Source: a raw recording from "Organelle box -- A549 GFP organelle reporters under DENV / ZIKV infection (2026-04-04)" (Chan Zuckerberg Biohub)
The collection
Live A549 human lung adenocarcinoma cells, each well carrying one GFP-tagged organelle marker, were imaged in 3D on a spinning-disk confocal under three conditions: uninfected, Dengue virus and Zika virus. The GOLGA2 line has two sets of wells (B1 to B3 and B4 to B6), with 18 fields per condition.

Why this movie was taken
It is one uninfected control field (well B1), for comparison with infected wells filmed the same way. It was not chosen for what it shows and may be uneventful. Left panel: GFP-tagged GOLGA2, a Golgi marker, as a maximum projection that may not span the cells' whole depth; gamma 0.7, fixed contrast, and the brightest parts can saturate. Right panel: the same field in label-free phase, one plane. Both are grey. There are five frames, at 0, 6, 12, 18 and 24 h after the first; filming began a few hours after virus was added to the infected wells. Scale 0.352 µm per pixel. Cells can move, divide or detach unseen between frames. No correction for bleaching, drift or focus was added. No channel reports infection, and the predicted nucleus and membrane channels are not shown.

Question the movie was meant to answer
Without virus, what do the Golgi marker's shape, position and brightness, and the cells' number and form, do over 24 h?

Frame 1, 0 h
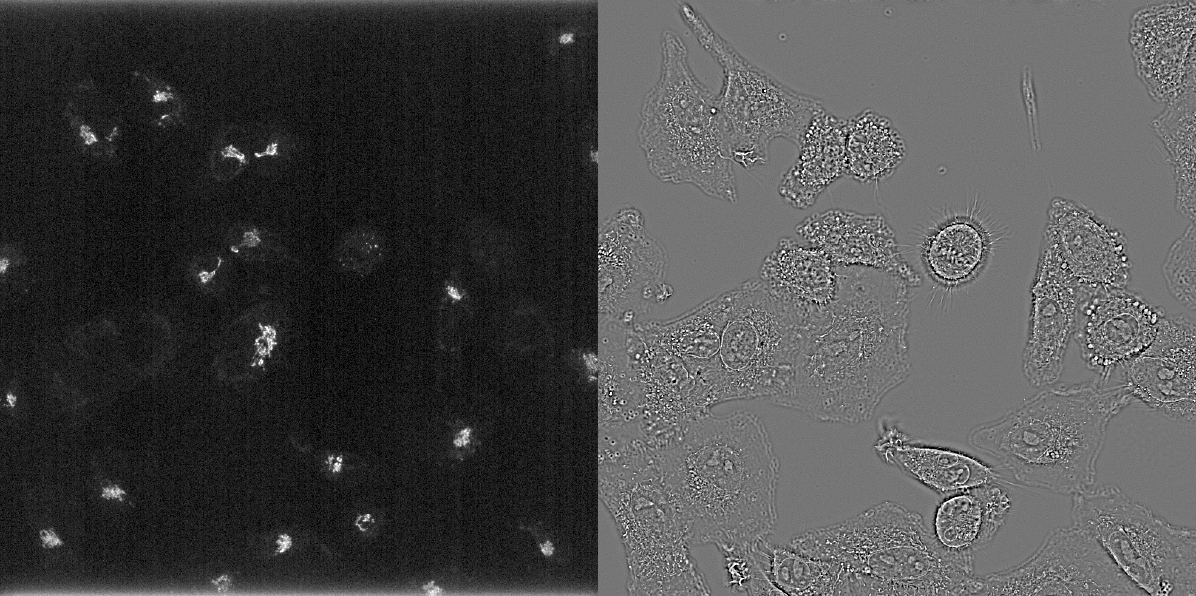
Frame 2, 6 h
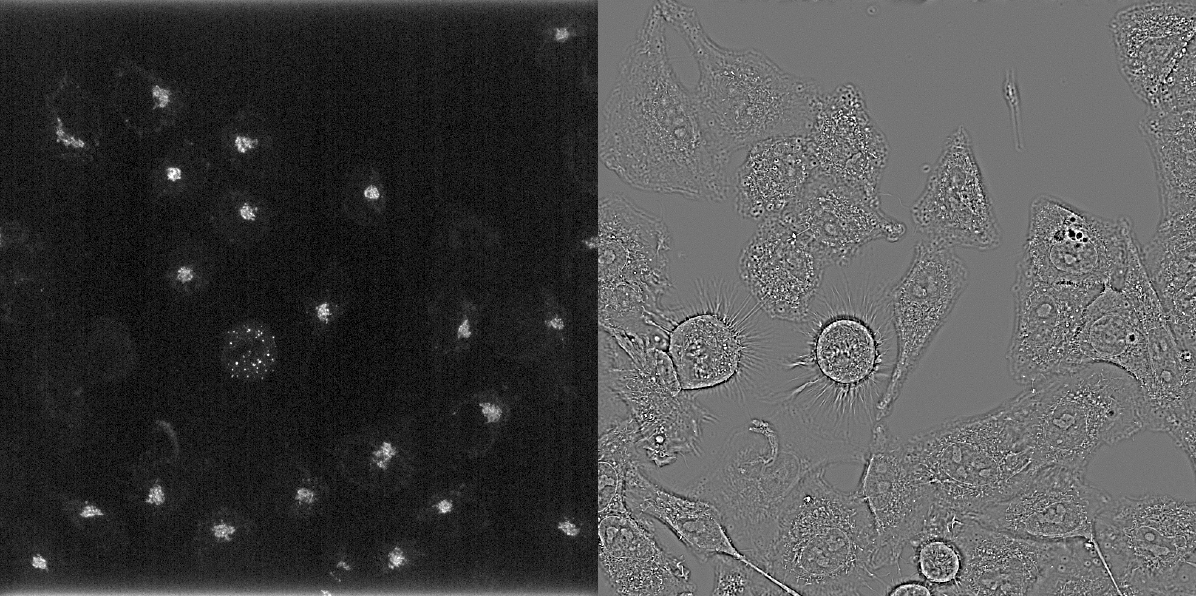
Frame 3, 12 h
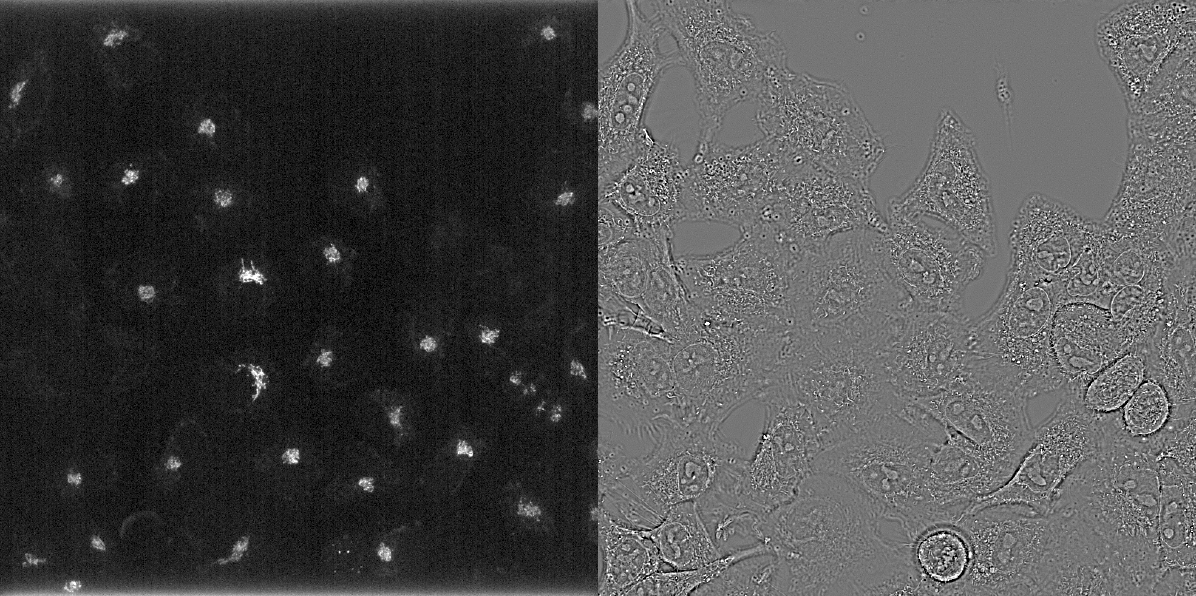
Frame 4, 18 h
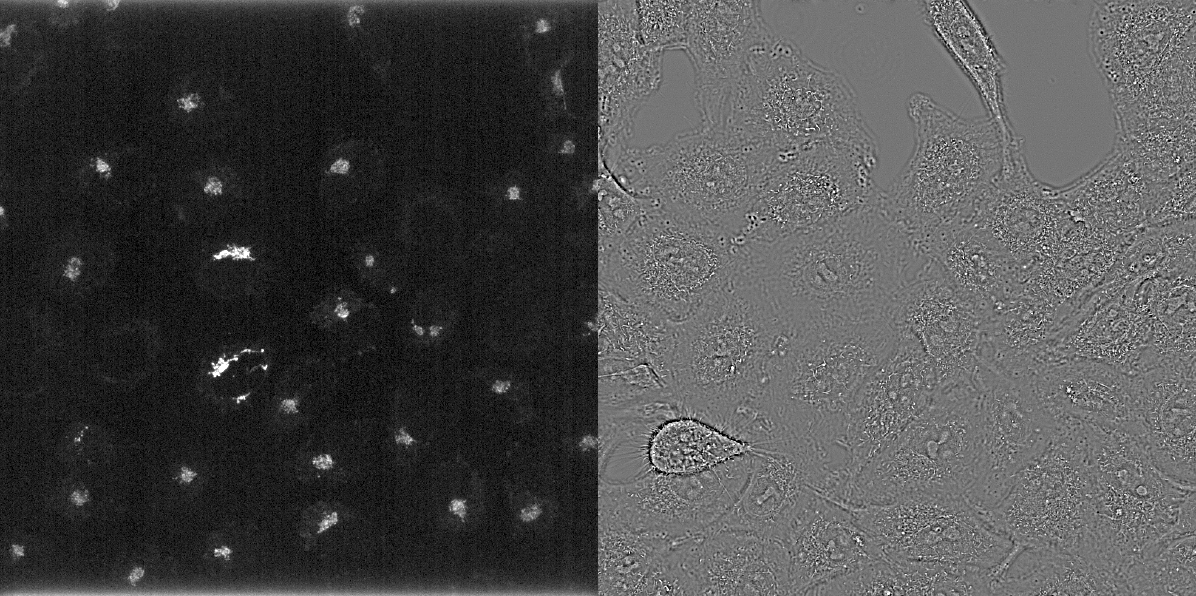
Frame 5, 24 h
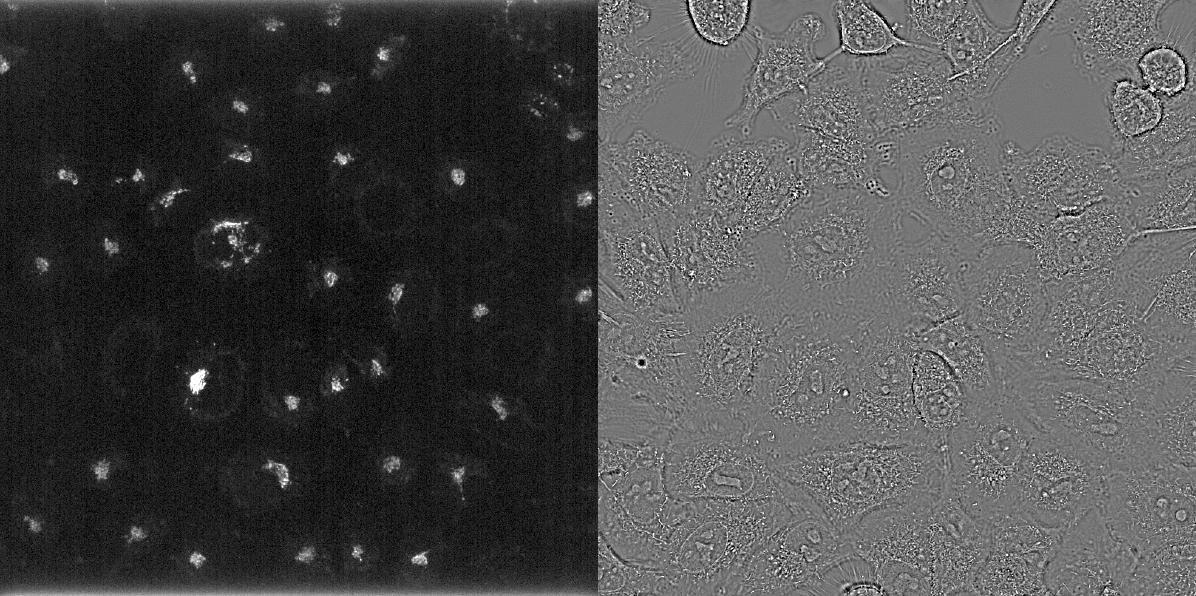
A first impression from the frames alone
Probable sister Golgi remodel in opposite directions at near-constant total signal. Seen: by 24 h the lower cell's curved, multi-piece ribbon is one dense cluster, while the upper cell's thick band is a broken network partly encircling the nucleus in a cell that is still flat. Inference: existing membrane is redistributed. The sisters may be out of cycle phase, or Golgi gathering may fluctuate reversibly. A flat, uninfected cell with a fragmented Golgi is also exactly the form that could be scored as a virus effect.

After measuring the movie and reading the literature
Two likely sister cells reshape their Golgi oppositely
In one pair of uninfected cells that probably came from the same division, over six hours one cell gathered its Golgi into a lump while the other spread it round the nucleus; the spreading resembles ordinary cell-cycle change, the gathering is less easily explained, and the cause is untested.

The untested parts come first. No phase or centrosome marker exists here, so the cause cannot be tested, and a search for other cells compacting as one of these did found no clear case in 117 unambiguous six-hour links across four uninfected movies. What follows concerns 1 of 1 probable sister pair.

The shape change itself is in the pixels. Between 18 and 24 h the lower cell's broken arc, covering about 250 degrees round the nucleus, becomes a dense cluster covering 120, while the upper cell's band becomes a broken network covering 290. Mean distance between parts falls from 8.3 to 3.8 µm in one and rises from 4.6 to 8.1 µm in the other. Both lie outside the central 90% of size ratios among the linked cells. The maximum projection hides depth and tilt could add to the effect, but is unlikely to account for pieces on opposite sides of a flat nucleus becoming one mass.

Sisterhood is inferred from one rounded cell with Golgi puncta at 6 h and the two brightest Golgi flanking its place at 12 h. An exchange of places would make each shape nearly unchanged, so it matters. It needs moves over 110 px, against 17 to 35 without it, and none of 18 links in that interval exceeds 58 px. The upper nucleus keeps a bar-shaped nucleolus; the lower could not be matched.

Near-constant total signal is not established. The upper cell changes by -18 to +21% depending on method, and clipping falls from 96 to 17 pixels in it but rises from 127 to 179 in the lower cell. Redistribution of existing membrane is therefore not shown.

The nearest paper opened, PMC7290758, finds compact Golgi in G1 and spreading round the nucleus through S and G2 in RPE1 cells. The upper cell fits, as does a cell in another well that went from compact to encircling. The lower cell does not fit simply: that study places re-compaction in prophase, but this cell is flat with clear nucleoli. A phase difference with S-phase variability is my best account, at about 55%; reversible gathering stays open on the strength of one cell. These cells are also about four to five times brighter than the field median, so reporter level or an unusual lineage may contribute.

Encircling Golgi also occur in two of three other uninfected movies, so this form alone should not be scored as a virus effect; its rate against infected fields was not measured. The finding is real in form and mostly ordinary in kind.

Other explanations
1. Reversible Golgi gathering in interphase, about 20%. For: the lower cell's arc, broken arc, cluster at 12, 18 and 24 h, nucleoli present at 24 h. Against: 1 cell; 0 clear encircling-to-compact cases among 117 links. The links at ratio 0.65 or less are divisions or merged objects (3) and mild tightening of already fairly compact Golgi (4).

2. The cells exchanged places, about 8%. For: a swap makes both shapes more alike over time (broken arc to broken ring, band to cluster); the lower nucleus could not be matched. Against: over 110 px crossing moves versus 17 to 35 px, 0 of 18 links that long, and the upper bar-shaped nucleolus.

3. High reporter level or a large, perhaps polyploid lineage as main cause, about 15%. For: totals are about four to five times the field median at 18 and 24 h and 2.2 to 2.6 times at 12 h; the 0 h bright cell was also extended; total correlates with spread over 406 uninfected objects (Spearman 0.53, a check, inflated by merged objects). Against: does not explain opposite changes in equally bright cells.

4. Projection, focus or clipping, about 2%. A maximum projection can hide depth and make a ribbon seen on edge look compact, so tilting could add to the change. It would not readily turn pieces on opposite sides of a flat nucleus into one cluster. Neighbours keep their form. Clipping affects totals, not spread.

5. Virus: excluded by the stated condition, barring contamination.

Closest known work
PMC7290758 (opened) is nearest. Same: living interphase cells pass from compact to nucleus-encircling Golgi through S and G2, with high S-phase variance. Differs: RPE1, RFP-TGN and centrin, dense sampling; spread-to-compact is placed in prophase, with compact Golgi again after division. I found no comparison of ordinary sisters diverging in the passages read. Its text on Figures 1 and 2 suggests they show the same forms. Left as new: one A549 pair in opposite forms, and one cell compacting while flat with nucleoli.

PMC8648732 (opened passages). Dengue and Zika expand or fragment GM130-stained Golgi; mock cells are described as dotted near the nucleus. Relevant to mis-scoring; no encircling uninfected Golgi in those passages.

PMC10941482, PMC13025926, PMC9263219 (not opened; abstracts). Ribbon unlinking in G2.

PMC8834581 (not opened; abstract). Review of Golgi-centrosome coordination in the cell cycle.

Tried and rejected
- Whole-field spread joins nearby Golgi; several of its 36 uninfected outliers are pairs, mitotic puncta or diffuse cells, so it is not a frequency of encircling Golgi. A first version returned nothing.
- Linking isolated Golgi over six hours: 117 links. Six had ratio 1.6 or more: the upper cell itself; one similar cell in other4; two cells rounded with puncta; one split into two pieces; one elongated. The rule misses fast movers and crowded or multi-piece cells, the lower cell included.
- Other2's encircling cell at 6 h could not be tied with confidence to a cell at 12 h, so it is not counted.
- Infected movies show many extended or fragmented Golgi late on. I did not compare rates: infection is not reported and merged objects confound it.

